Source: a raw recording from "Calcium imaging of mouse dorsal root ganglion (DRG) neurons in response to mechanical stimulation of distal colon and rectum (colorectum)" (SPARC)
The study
The authors image whole dorsal root ganglia (DRGs) ex vivo, still connected to the distal colon and rectum, to characterise how colorectal sensory neurons respond to mechanical and chemical stimuli and where these neurons lie among thoracolumbar and lumbosacral DRGs.

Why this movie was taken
It is one of many recordings across animals, ganglia and stimuli, not chosen for what it shows. It films the T12 DRG of a 19.7-week female mouse, zymosan group (treatment not explained). VGLUT2-Cre sensory neurons express GCaMP6f (brighter when calcium rises); widefield. From the file name, the stimulus is probably graded colorectal distension (15 to 60 mmHg); onset times are not recorded. 'Lyr2' may mean a focal layer (unsure). Only a small share of the neurons serve the colon. Top: fluorescence as deposited, reduced in size. Bottom: the same field, aligned, each spot's rise over baseline relative to its surroundings (black none, white 4%), lightly smoothed; it hides field-wide changes, and focus shifts, movement, debris or dust can light it up. 175 frames, 0 to 34.8 s, one kept in 12, so brief events can be missed. The record's frame rate and pixel size do not fit this file; scale unknown.

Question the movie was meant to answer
Do any neurons in this ganglion change their calcium signal during the probable distension, and if so, which, when and for how long?

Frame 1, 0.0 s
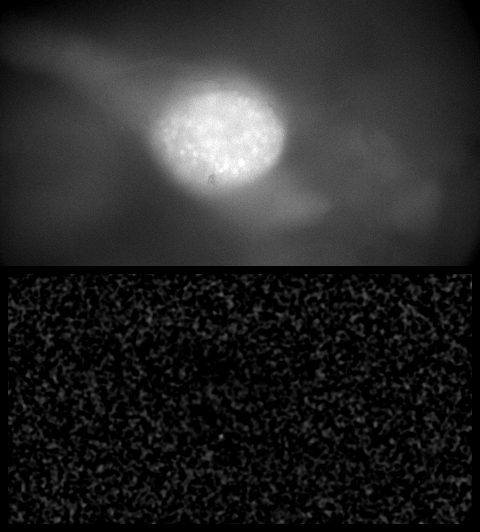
The T12 ganglion houses the cell bodies of sensory neurons whose single axon splits, one branch running out to peripheral tissue and the other into the spinal cord. Tapered bundles leave the ganglion at opposite ends, probably the spinal nerve and dorsal root, although this view cannot say which is which. When the colorectal wall stretches, mechanically gated channels in colonic endings should depolarise them. Spikes then travel to the soma, open voltage-gated calcium channels there, and GCaMP6f brightens within a fraction of a second, fading more slowly as calcium is cleared. Most T12 neurons serve skin, muscle or other viscera, so distension should recruit only a few scattered cells, with higher-threshold ones joining at higher pressure.

At present the ganglion looks quiet. Its packed somata glow steadily, and a few stand out near one margin; that resting brightness may reflect more GCaMP6f, higher resting calcium or better focus, so it does not show firing. Over the ganglion the rise above baseline is no stronger than in the surrounding tissue, except for one faint, compact point among those bright marginal cells, rather small for a soma. It could be a small neuron with slightly raised calcium, but slight movement of a bright cell, or of the dark speck nearby, could produce it too; only its time course can tell.

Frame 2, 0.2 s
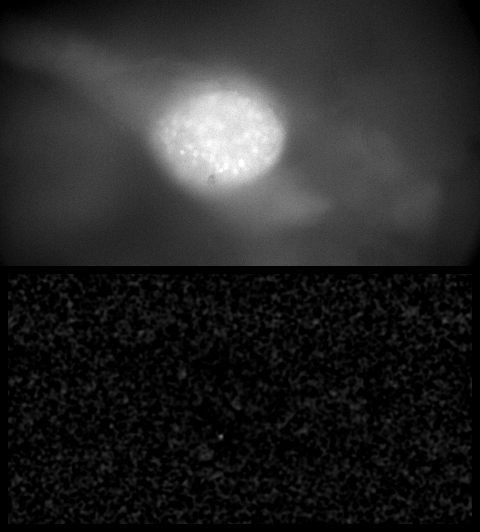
The ganglion stays quiet over this fifth of a second. No new soma clearly rises above the flicker, so there is no sign yet of colonic afferents being recruited together. The small point among the bright marginal cells is still in the same place and just as strong, which makes a single-frame noise blip unlikely.

If this is a neuron, its calcium is being held slightly up rather than falling after an isolated spike, as low-rate ongoing firing or slow clearance could do. A small, constant offset of a very bright cell against its baseline would look the same, so I would not call it a response. The faint, broader patch beside the dark speck is probably the speck's edge shifting, not a cell firing. With no onset seen, nothing here can be tied to distension.

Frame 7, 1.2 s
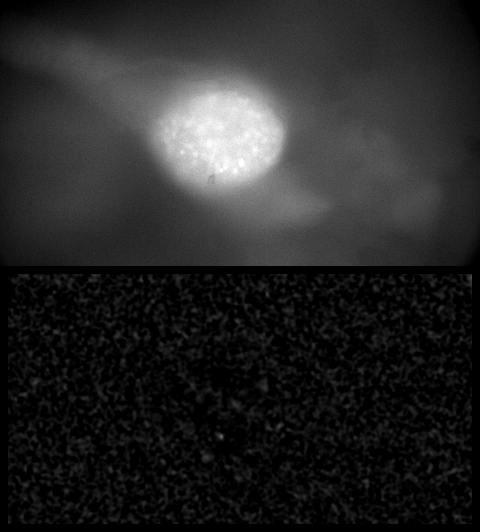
The ganglion still shows no convincing recruitment of colonic afferents over this second. The point among the bright marginal cells weakens at about 0.6 to 0.8 s and returns by 1.2 s, now slightly elongated, so its signal is not held steadily up as I suggested earlier. A neuron firing irregularly could give such a dip and return. However, the patch beside the dark speck strengthens as the point fades, then weakens as it recovers. That opposing change favours a slight tissue shift or refocusing over two independent calcium signals.

A faint patch near the opposite margin of the ganglion appears by 0.4 s, is clearest at about 0.6 s and lingers weakly, changing outline. A soma filling with calcium should keep a fixed shape as it brightens and fades, so this is probably residual movement too, though a weakly active, out-of-focus neuron remains possible. Any distension so far has produced no detectable somatic response here, or has not begun.

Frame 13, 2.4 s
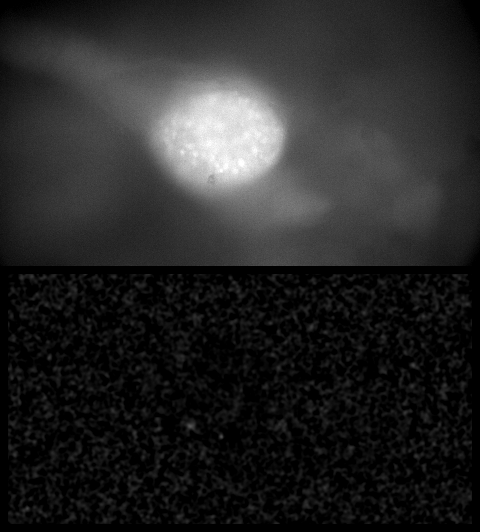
One neuron in the ganglion may now be raising its calcium, the best candidate so far. A weak, smeared patch among the bright marginal cells, from about 1.4 to 1.6 s, gathers into a compact, roughly soma-sized spot by 2.0 s. It is strongest around 2.2 s and still present at 2.4 s. Such a rise would fit a short train of spikes letting calcium into one soma, with the soft halo probably light scattered from a cell slightly below focus. The signal is only about 1% above baseline, however, and its early change of outline could still be a small tissue shift.

The earlier point shrinks and weakens, while the patches beside the dark speck and near the opposite margin fade into the flicker. The point and speck patch no longer change in opposition, which weakens my earlier argument for a shared shift. One possible cell is not group recruitment; ongoing activity unrelated to the colon would look the same.

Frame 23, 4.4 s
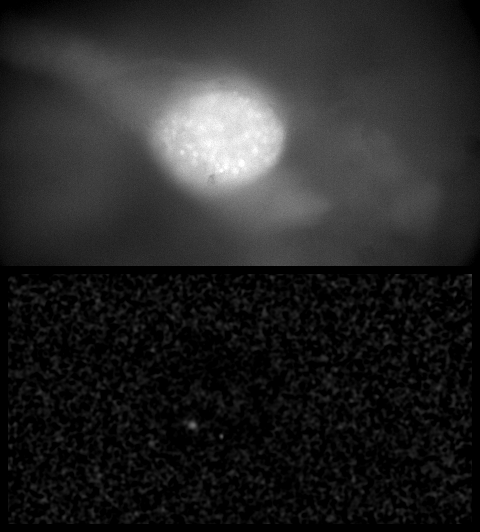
The candidate neuron is keeping its calcium raised, and the case for real firing is stronger. Its spot stays in the same place for the whole two seconds, peaks near 1.6% above baseline at 3.2 s, dips to about 1% around 3.8 to 4.0 s and is back near 1.6% at 4.4 s. In DRG somata, GCaMP6f fluorescence usually returns to baseline within 1 to 2 s (PMC6513768), so a neuron would need repeated spikes to keep topping up its calcium. The swings, with the earlier peak at 2.2 s, come about a second apart and exceed the flicker of the quiet ganglion, so they may be separate short bursts, each only partly cleared before the next.

The earlier point stays near 1% throughout and does not follow these swings. That argues against one shared shift explaining both, although focus could affect cells at different depths differently. No other soma clearly joins, so colonic recruitment remains undemonstrated; ongoing firing in one neuron is just as plausible.

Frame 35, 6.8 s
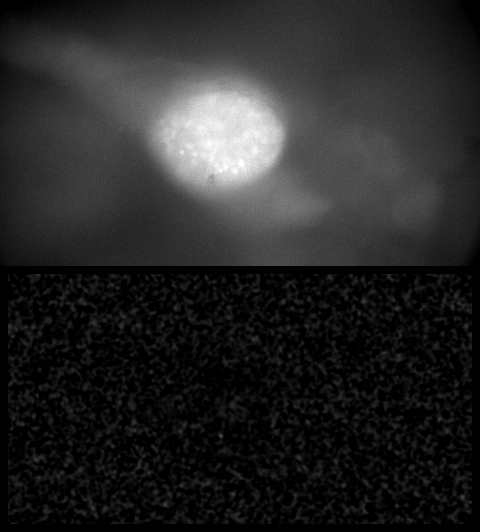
The candidate neuron has probably stopped firing, or slowed greatly, and is clearing its calcium. Its spot falls steadily from about 1.6% at 4.4 s to 1% by 5.4 s, is a weak trace by 6.0 s, and is lost in the flicker by about 6.4 s. It fades mostly in place over about 2 s, as expected when spikes cease, pumps and mitochondria remove calcium from the soma, and GCaMP6f releases it. With the gradual rise from about 1.4 s, this makes one episode of roughly 5 s, and strengthens the case for a real transient, although slow refocusing remains possible.

The earlier point outlasts it, so the two are independent. It is smaller than the candidate and has sunk from about 1.4% at the start to 0.7% or so, with no clear burst. A perfectly fixed offset would not decline like that; slow calcium clearance in a small bright cell, or slow drift, could. No other soma clearly joins; one brief episode could be spontaneous or a response to distension.

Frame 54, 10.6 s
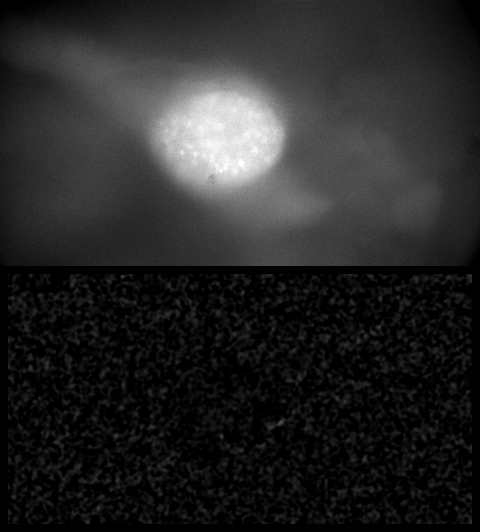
A second neuron among the bright marginal cells probably fires. It lies on the far side of the persistent point from the earlier candidate, about a third of the ganglion's length away from it, and the earlier candidate stays silent, so this is not the same cell firing again. Its soma shows a faint rise at 7.2 s, becomes a compact spot peaking near 1.4% at 7.8 s, has lost about half by 8.8 s and is gone by about 10 s. A short burst followed by calcium clearance would explain it. Two separate cells active in turn, each in its own rounded outline, favours firing over slow drift in focus, but does not show whether colonic stretch drives either. The point between them persists, again arguing that its signal is independent.

A different signal starts faintly at about 9.4 s and is clear by 10.4 s at the ganglion's margin, beyond the bright cells toward one nerve bundle. It is elongated, and weaker fragments follow the same edge. The whole ganglion shifts by a small fraction of a soma's width between 10.0 and 10.8 s, so the edge has probably moved, perhaps pulled through its attached nerves if the colon moved. A marginal neuron beginning to fire remains possible; a rounded, stable spot would support that.

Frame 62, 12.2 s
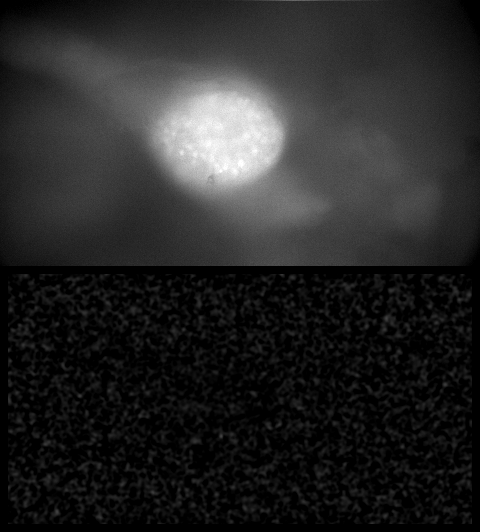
The ganglion returns to quiet, and the marginal signal now looks more like the tissue settling back than a neuron firing. It is still elongated at 10.8 s, weakens by 11.4 s, recovers slightly at 11.6 to 11.8 s, shrinks to a small point at 12.0 s and is fading by 12.2 s. The weaker fragments along the same edge fade too, and the ganglion's small displacement reverses at about 12 s, together with them. A soma clearing calcium should dim within a fixed, rounded outline; this signal changes outline and never rounds up, as expected if the edge moved slightly and relaxed. Its duration of about two seconds would also suit a weak calcium transient, so a neuron is not excluded.

The neuron that fired at about 7 to 10 s shows at most a trace of a new rise by 12.2 s, and no other soma joins. The small point near it persists unchanged, so it does not share the edge's movement. Colonic recruitment is still not demonstrated.

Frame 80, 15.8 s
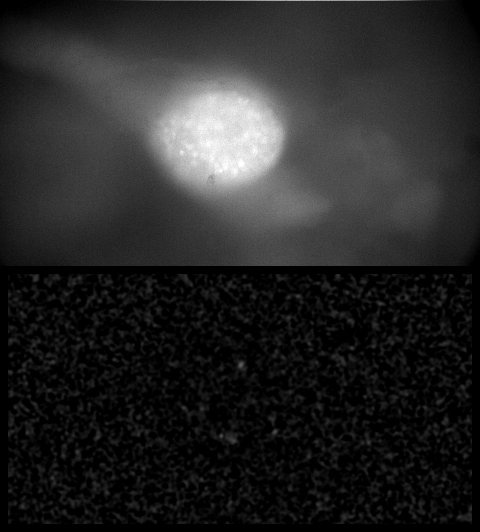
Two neurons are probably active now: the one that fired at about 7 to 10 s, and a new one near the opposite margin of the ganglion. The first begins a second episode at about 12.4 s, peaks near 1.2% at 13.2 to 13.4 s, dips to a faint, broader patch at 13.8 s, is strongest and compact at 14.8 to 15.0 s (about 1.6%) and is fading by 15.8 s. A calcium signal lasting about 3 s needs repeated spikes, probably two bursts with partial clearance between them. Its return to the same soma-sized place strengthens the case for intermittent firing.

The second begins faintly between 14.6 and 15.2 s and is a rounded spot, about 1.3% up, by 15.8 s, as the first cell fades. This timing does not suit one shared input driving both together, although colonic afferents with different thresholds could respond at different times. A weak spot also returns at the edge that probably shifted earlier, but the ganglion as a whole hardly moves during either rise. The new signal's time course will be the test. Neither cell can yet be linked to distension.

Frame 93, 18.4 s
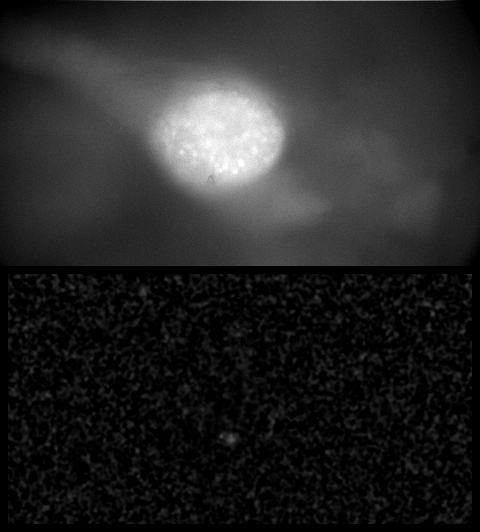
The second neuron, near the opposite margin, completes what looks like one calcium transient. Its spot stays rounded and in place, is strongest at about 16.4 s (2%), dips at 17.0 s, rises again to about 1.5% at 17.2 to 17.4 s and is lost by 18.0 s. With its start near 15 s, this episode of about 3 s fits two short bursts followed by calcium clearance. It passes the test of shape and time course that the edge signal failed. The ganglion shifts very slightly between 16.6 and 18.2 s, so movement may sharpen the fall, but the rise and main peak come earlier.

Among the bright marginal cells the signal never fully returns to baseline: it stays faint and broad, then becomes clear again at 18.4 s. It is now centred about half a soma's width nearer the persistent point than the cell that fired before, so a close neighbour overlapping that cell is at least as likely as another burst in it; in a second recording of this ganglion, two adjacent somata light up separately here. The cells on the two sides again peak at different times, which suits independent firing or different thresholds. Too few cells are active to demonstrate colonic recruitment.

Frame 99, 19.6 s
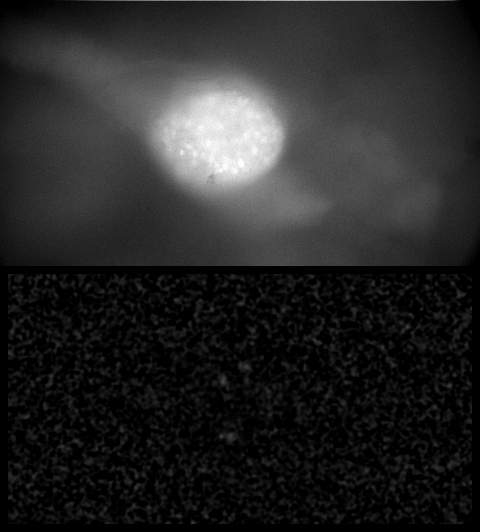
Two neurons near the margin opposite the bright cells may be starting to fire almost together, the first such pairing here. Both are faint traces by about 18.8 to 19.0 s, are visible by 19.2 s and remain at 19.6 s as separate patches about 1% up. The one nearer the margin lies almost a soma's width from the cell that produced the transient at 15 to 18 s, so it is probably that cell's neighbour.

Near-simultaneous onset is what colonic afferents of similar threshold would show if pressure stepped up. It is also what a small tilt or focus shift would do to neighbouring cells, and the patch farther from the margin is somewhat elongated. The ganglion's last detectable shift came at about 18.2 s, however, and it is steady while both patches rise, which weakens that explanation. A rise and decay within rounded outlines would favour firing.

The signal among the bright marginal cells stays raised but weakens by 19.6 s, so firing there is probably slackening and calcium clearing. Recruitment by distension remains possible, not demonstrated.

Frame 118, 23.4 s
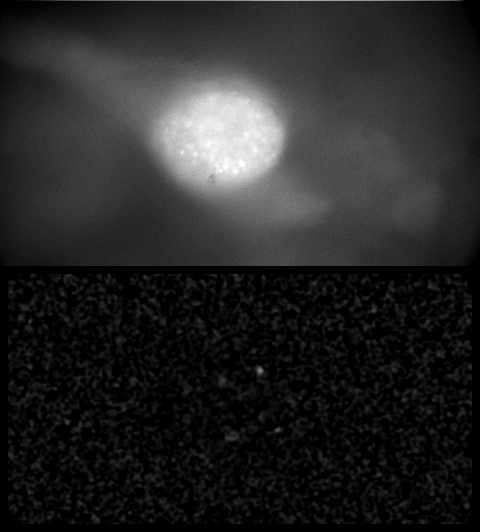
A new neuron near the margin opposite the bright cells has probably begun firing, and it is the clearest candidate so far. Apart from a brief trace at 21.4 s, its soma shows nothing above the flicker up to 22.2 s, is already compact and distinct at 22.8 s, about 1.7% up, and is at least as bright at 23.4 s. A rise within about 0.6 s fits a spike burst opening somatic calcium channels better than slow drift in focus. The ganglion makes a very small shift at about 23.2 s and its edge lights up as an elongated streak at 23.4 s, both after this onset, so movement does not readily explain it. Decay in place is still needed.

The two patches that seemed to start together now diverge: the one nearer the margin peaks at about 20.4 s and fades by 22 s, while the other holds about 1% and is still present. Shared drive is therefore less likely than I suggested. The faint signal among the bright marginal cells persists, but the small point beside it, present since the start, fades away between about 21.6 and 23.2 s, so it was not a fixed offset. Any link to distension remains unproven.

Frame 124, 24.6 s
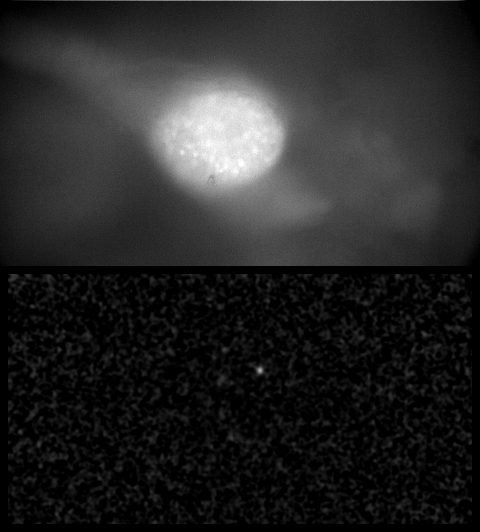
The new neuron near the margin opposite the bright cells is holding its calcium up, so it is probably still firing. Its soma stays distinct in every frame from 23.4 to 24.6 s, ending compact, rounded and somewhat stronger, about 2.3% up. Roughly 1.8 s after it became distinct there is no decay, so continued spikes are probably replacing the calcium that the soma clears; one brief burst should already be fading.

The streak at the ganglion's edge is gone by about 24.0 s, while this cell does not dim with it, which further separates its signal from that small shift. A second spot nearer the bright cells shows at 23.6 to 23.8 s and then vanishes, too briefly to call a neuron's response. The deeper patch on the new neuron's side and the faint signal among the bright marginal cells are both weaker but still present. A sustained discharge would suit a slowly adapting colonic afferent under held pressure, but one cell without a known onset cannot show that.

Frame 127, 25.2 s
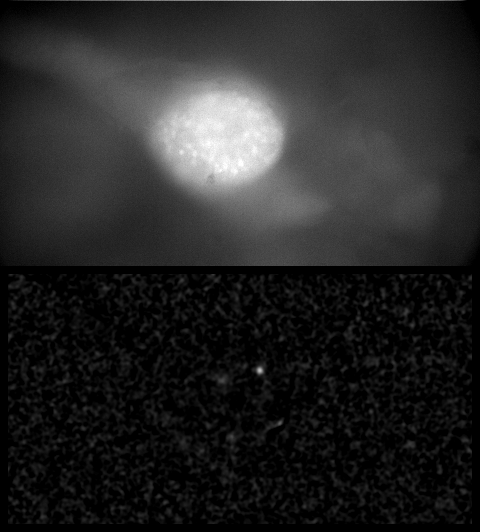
The new neuron near the margin opposite the bright cells is still holding its calcium up, now about 2.4 s after it became distinct. Its soma stays compact and in place, with no decay and a slight further rise to about 2.7%. Spikes are probably still arriving fast enough to balance calcium clearance, so this looks like a train rather than one burst.

The deeper neuron inside the ganglion, weakly raised since about 19 s and never fully cleared, strengthens again to about 1% by 25.2 s. It is a broad, soft patch in the same place as before, as light scattered from a soma below focus would look.

The ganglion shifts very slightly at about 24.7 s, and its edge streak returns at 25.0 s and sharpens by 25.2 s. The new neuron hardly changes with it, but the deeper patch brightens just afterwards, so movement could contribute to so weak a signal. A faint signal also remains among the bright marginal cells. Overlapping signals that began seconds apart do not yet demonstrate colonic recruitment.

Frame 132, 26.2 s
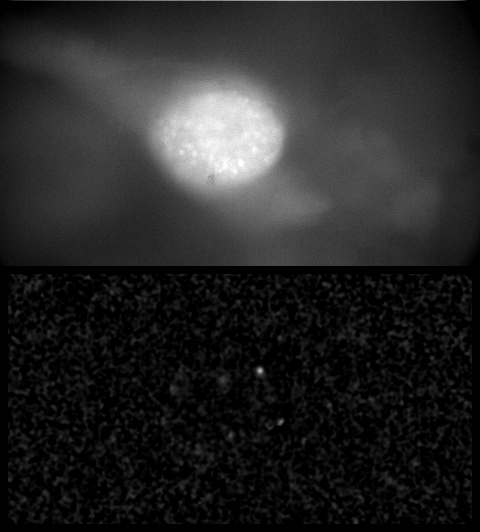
The new neuron near the margin opposite the bright cells is still holding its calcium up, about 3.4 s after it became distinct, so its spike train has probably not ended. Its soma dims slightly around 25.4 to 25.6 s and recovers by 26.2 s, a swing too close to flicker to count as a pause. This plateau already outlasts the whole 3 s transient seen earlier on this side.

The deeper neuron stays weakly raised in the same broad patch, clearest near 25.6 s and fainter by 26.0 s; its firing may be slackening.

The ganglion's edge signal shrinks from a streak to a compact spot by 25.8 s and stays there, still slightly elongated. That reopens the possibility of a marginal neuron, though a bright edge held slightly displaced would also persist. Among the bright marginal cells a compact spot of about 1% persists, in the place of the probable neighbour rather than of the cell that fired at 7 to 15 s. No group of cells starts together, so colonic recruitment is still not demonstrated.

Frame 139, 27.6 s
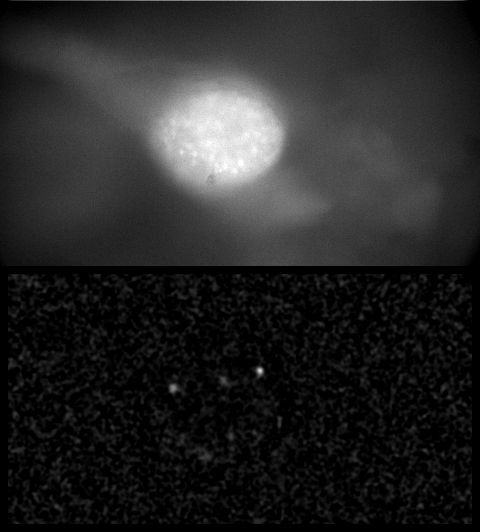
A further neuron, at the end of the ganglion away from the edge streak and near the other nerve bundle, has probably begun firing. Its soma is a faint trace at 26.2 s, becomes a compact spot by 26.8 s and reaches about 2% above baseline by 27.6 s. Building over more than a second in a rounded outline suits spikes arriving repeatedly and adding calcium faster than the soma clears it. Decay in place would strengthen this.

The sustained neuron shows no decline, about 4.8 s after it became distinct, and is now perhaps at its brightest, so its train probably continues. The deeper neuron stays weakly raised. Three overlapping signals with staggered onsets could reflect colonic afferents of different thresholds as pressure rises, or independent firing.

The edge spot fades by 27.2 s and returns as a thin line, so I withdraw the marginal neuron suggested last time: movement is likelier. A faint patch beside the dark speck also suggests slight movement.

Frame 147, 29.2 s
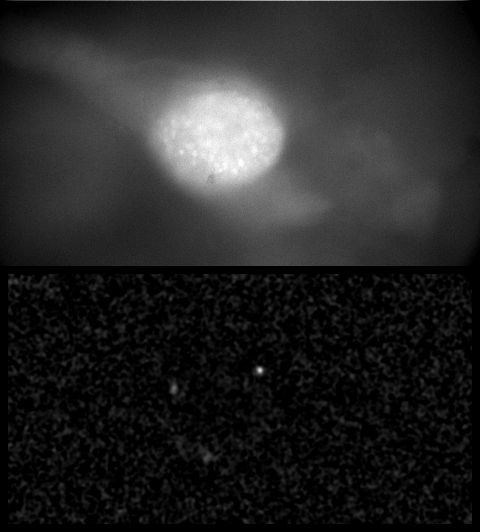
The sustained neuron is probably still firing while the ganglion's weaker signals subside. Its soma stays compact and about 3% up at 29.2 s, some 6.4 s after it became distinct, so calcium entry still roughly matches clearance. A slowly adapting colonic afferent under held pressure would behave this way, as would a tonically active cell of another target.

The neuron near the other nerve bundle stays between about 1.7 and 2.2% to 28.8 s, then weakens to 1.4% by 29.2 s, as slackening spikes would allow. Its outline also narrows and lengthens from about 28.4 s, which calcium clearance alone should not cause. The ganglion as a whole hardly moves over this interval, so a local change of focus, or flicker in a weak signal, may contribute; the decay only partly supports firing.

The deeper neuron fades toward the flicker by about 29.2 s, probably clearing its calcium, and the faint signal among the bright marginal cells is lost too. The edge line disappears while the patch beside the dark speck persists. No new soma joins, and recruitment by distension remains undemonstrated.

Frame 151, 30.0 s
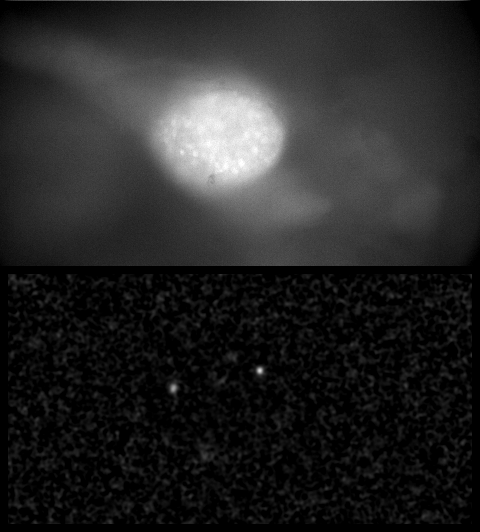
The neuron near the other nerve bundle has probably fired again before clearing its calcium. Its soma recovers from 1.4% at 29.2 s, rounds up by 29.6 s and reaches about 2.3% by 30.0 s. A renewed run of spikes would add calcium on top of what remained, so the fall I read as possibly slackening firing was a dip, not the end of the episode. The whole ganglion shifts slightly at about 29.4 s, however, in the middle of this recovery, so part of it could be restored focus.

The sustained neuron stays compact and near 3%, about 7.2 s after it became distinct, barely changing across that shift while the other recovers. One shared shift therefore does not easily explain both, and its discharge probably continues. A faint, soft patch appears from about 29.6 s close to the margin near the sustained neuron. It lies about three somata from the deeper neuron, nearer the margin, so it would be another cell, but it is still weak. Two concurrently active cells would suit colonic afferents under held pressure, yet their separate onsets leave recruitment unproven.

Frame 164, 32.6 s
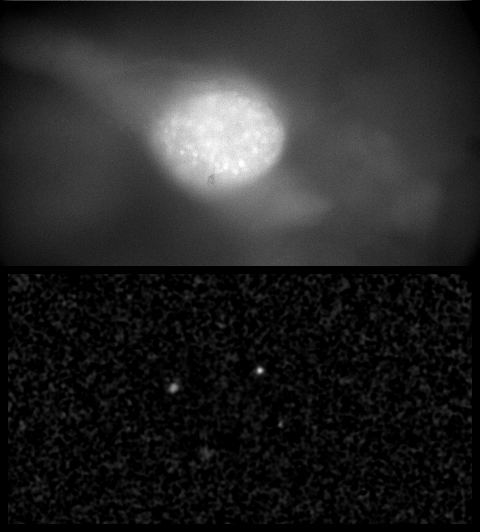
The sustained neuron is probably still firing, about 9.8 s after it became distinct, making this the longest strong episode here. Its soma stays compact at about 2.5 to 3% without a clear decline, so calcium entry still balances clearance. A lasting focus change at one bright cell could also give such a plateau, and only a fall in place would separate the two.

The neuron near the other nerve bundle dims from about 2.4% at 30.4 s to 1.4% at 31.0 s, then is back near 2.4% by 31.6 s and about 2% at 32.6 s. The ganglion does not shift during this dip and the patch beside the dark speck does not follow it, so slackening and renewed spiking explain it better than movement, although its outline changes too.

The soft patch close to the margin, a different cell from the deeper neuron, reaches about 0.9% near 31 s and fades after 32.2 s, as a brief weak transient would. The deeper neuron itself is no more than a trace. A narrow signal at the edge from about 30.2 s is probably movement again. With no new group joining, distension-driven recruitment remains unproven.

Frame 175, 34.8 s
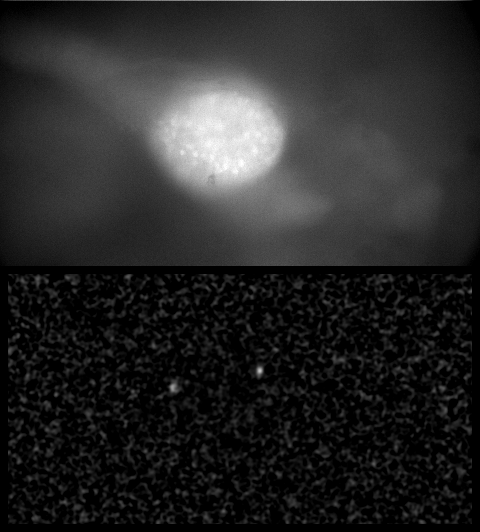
The recording ends with two neurons still holding their calcium up, probably by continued firing. The sustained neuron, about 12 s after it became distinct, dims slightly by 33.2 s and then holds between 2 and 3%, so its spikes may have slowed a little without stopping. The neuron near the other nerve bundle, about 8 s into its episode, dips again to 1.6% at 33.0 to 33.2 s and returns to about 2.2%. This is its third dip, after those at 29.2 and 31.0 s, so it may be firing in bursts about 2 s apart. The final frame is noisier everywhere, so altered outlines there mean little.

The edge signal fades gradually and is lost by about 34.6 s, the patch beside the dark speck lingers weakly, and both cells persist. This separates them further from the edge's movement, though neither has yet shown the fall to baseline that would rule out a lasting focus change.

Across the movie, several scattered neurons probably fired at staggered times, mostly in brief or weak episodes before these two long, strong ones. Slowly adapting colonic afferents would suit that pattern, but so would ongoing firing for other targets; without pressure times, distension cannot be assigned as the cause.

